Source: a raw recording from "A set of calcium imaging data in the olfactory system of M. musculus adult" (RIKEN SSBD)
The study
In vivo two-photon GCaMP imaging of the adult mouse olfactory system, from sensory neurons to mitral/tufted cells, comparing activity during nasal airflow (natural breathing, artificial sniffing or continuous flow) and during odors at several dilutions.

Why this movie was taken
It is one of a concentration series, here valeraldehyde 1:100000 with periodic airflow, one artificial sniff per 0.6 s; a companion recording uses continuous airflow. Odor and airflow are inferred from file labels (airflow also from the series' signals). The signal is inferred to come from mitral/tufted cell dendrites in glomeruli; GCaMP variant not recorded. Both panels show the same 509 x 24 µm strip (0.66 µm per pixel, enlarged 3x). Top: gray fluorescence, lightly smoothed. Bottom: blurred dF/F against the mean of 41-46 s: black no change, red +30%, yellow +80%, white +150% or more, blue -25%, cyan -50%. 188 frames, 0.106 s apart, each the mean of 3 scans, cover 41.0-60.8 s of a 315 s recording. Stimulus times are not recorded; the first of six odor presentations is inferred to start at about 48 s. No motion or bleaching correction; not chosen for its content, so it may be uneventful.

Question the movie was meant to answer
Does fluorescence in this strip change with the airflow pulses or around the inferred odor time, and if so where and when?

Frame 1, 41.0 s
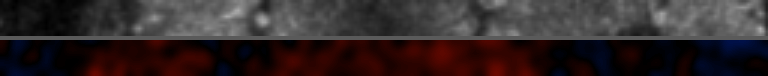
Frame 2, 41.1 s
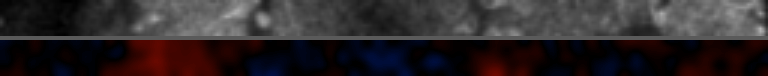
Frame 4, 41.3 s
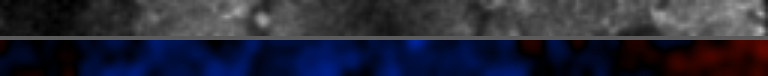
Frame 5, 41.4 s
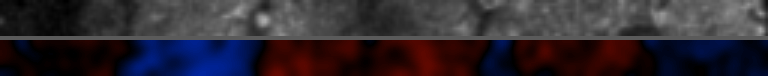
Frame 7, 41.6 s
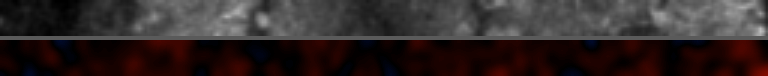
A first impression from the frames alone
Domains most strongly paced by airflow are also the ones that respond to valeraldehyde. The middle and patch swing about 10% with each sniff and respond at about +100% and +140%. The other two swing 3-5% and respond at about +10-15% or not clearly. This match could mean that receptor neurons with strong airflow drive also dominate here, or that sniff pulses carry trace valeraldehyde from the tubing, so that part of the 'airflow' rhythm is really odor. The unchanged swing after the odor argues somewhat against contamination by that delivery. Unequal labelling or background fluorescence could scale both signals together. Only four domains are compared.

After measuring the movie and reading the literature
Two airflow-paced glomeruli are also the two odor responders
In one strip of one mouse's olfactory bulb, the two of four domains that pulse most with each artificial sniff are also the two that respond strongly to dilute valeraldehyde, but with so few domains and one odor the match could easily be chance.

The tests that would decide this (many glomeruli, a second odor, clean tubing, the other five presentations) cannot be run here. What can be said concerns four domains in one strip.

All four fluctuate with the artificial sniff. Patch and middle swing about 10% either side of their mean, the domain beyond the dark gap and the bright end about 4%. The same two rise by about 148% and 94% when odor arrives near 49 s; the others by about 10%, near noise for the end. So the reader's observation holds for 2 of 4 domains, in every time window and in core regions. Averaging lowers all rhythms by the same 5%.

In continuous flow the rhythm disappears into noise in all four, yet the same two respond to odor, +142% and +84%. Their odor response therefore does not need the airflow rhythm. Motion is too small, and patch and middle cycle about 120 degrees apart.

Unequal labelling alone is unlikely. Dilution by background would shrink odor and airflow signals together, but odor exceeds rhythm 9-15 fold in the strong domains and about 2.5 fold in the weak ones, and the weak end is as bright as the patch. Inside the middle both signals dip where tissue is dark, so background may feed the pixel-level correlation.

Trace odor remains possible. Weak domains have more rhythm than their odor response predicts, but a saturating response could do that. The strong rhythms did not grow after the odor, which speaks only against new contamination; the weak ones fell by about a fifth to a third. Middle peaks before patch in both conditions, as trace odor would predict.

Several measurements speak against a general link. Middle leads on rhythm, patch on odor peak. Within-domain correlations disagree in sign. The end may respond late in continuous flow. A bright spot responds to odor with little rhythm, although mixed light from its two neighbours explains it. Chance gives the match one time in six, or one in three if strong domains must be adjacent.

Glomerulus-specific airflow drive is known (PMC13116878, opened; Iwata et al. 2017 through citing papers). The probable source could not be read. What remains new is a match in 2 of 4 domains for one odor. The cause, mechanosensory or otherwise, is untested. The fair verdict is a true local observation with an undecided interpretation, most simply explained by known glomerular diversity and small numbers.

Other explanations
1. Unequal labelling, background or offset scales both signals: about 8% as the whole cause. A common divisor would leave odor/sniff ratios equal, but they are 9-15 against about 2.5 by peak and 2.5 against 0.6-0.8 by mean. The weak end is as bright as the patch (0.329 vs 0.303), and raw fluorescence swing keeps the grouping (0.044, 0.034 vs 0.013, 0.021). For it: in the middle both signals dip in the dark centre. A nonlinear indicator could alter ratios.
2. Trace valeraldehyde in the airflow: not excluded, about 12%. For: same two domains; in both the baseline rhythm and the first odor burst the middle peaks before the patch (inferred). Against: weak domains have more rhythm per unit odor response than the strong ones (but a saturating dose curve could do this); strong domains' rhythm did not grow after the odor; gray baseline in continuous flow is not raised (patch 0.300 vs 0.303, middle 0.164 vs 0.172). But in beyond and end it is higher (0.268 vs 0.230; 0.348 vs 0.329), and separate scans and adaptation weaken this test. Loss of rhythm in continuous flow fits both readings.
3. A real general link between airflow drive and odor response: about 18%, including the receptor version below (0.13).
4. Light spill: explains the bright spot. For the domain beyond it is doubtful: its odor trace follows the middle (r 0.79, slope 0.11), yet rhythm (0.031 near, 0.044 far) and odor peak (0.072 near, 0.107 far) grow away from the border.
5. Motion: about 2%. Shift under 0.1 um; patch and middle differ by about 120 degrees.

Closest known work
Nearest opened: PMC13116878. Basal activity differs stably between glomeruli and depends partly on airflow and slightly on ambient odor; it cites airflow responses varying by glomerulus. Same: glomerulus-specific airflow drive. Differs: basal level, with no comparison to one odor's amplitude in the passages read. Left as new: only the 2-of-4 match for valeraldehyde in this strip.
- Iwata et al. 2017 (no PMC id found; not opened; known through): probable source; glomerulus-specific airflow rhythm and odor phase shifts. Amplitude pairing not verified.
- PMC12506969 (opened): airflow discrimination; states airflow activates the bulb more broadly than odor. Fits four paced domains and two strong odor responders. Differs: interneurons and behavior.
- PMC6597857 (opened): artificial inhalation of clean air excites 9.5% of superficial tufted and no mitral cells tested; notes incomplete odor clearance. Differs: cell bodies; no amplitude correlation in the passages read.
- PMC7378796 (opened): sniff-locked GCaMP signals in sensory neurons and bulb output cells. Differs: no such comparison in the passages read.
- PMC8691435 (opened): honey bee air-pulse responses, argued not to be residual odor. Different organism.
- PMC6596515 (Wu 2017) and PMC4299258 (Connelly 2015): tried, not in the open collection.

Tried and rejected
- Treating columns as independent: rho 0.78 is inflated and within-domain signs disagree.
- Gray-panel dF/F: larger values (0.146, 0.195, 0.058, 0.064) because the display black level is shifted and peaks clip; same grouping.
- Phases from checks were not compared, as fitted frequencies and time origins differ; a check uses one of each.
- First motion script failed; redone with a positive control.
- 'The bright end does not respond': not secure. In continuous flow it rises near 50.5 s (0.6 s mean 0.136 vs odor-free maximum 0.060), but it also fluctuates spontaneously. If real, the weak group is weak rather than silent.
- My earlier suggestion that the domain beyond is mostly spill: weakened by a check.
- Three-scan averaging as cause: it lowers a 1.667 Hz rhythm by about 5% in every domain alike, so it cannot make the split; it may round odor peaks. The 4 um blur mixes borders, but core regions keep the split. Excerpting to one presentation could mislead, and cannot be checked.

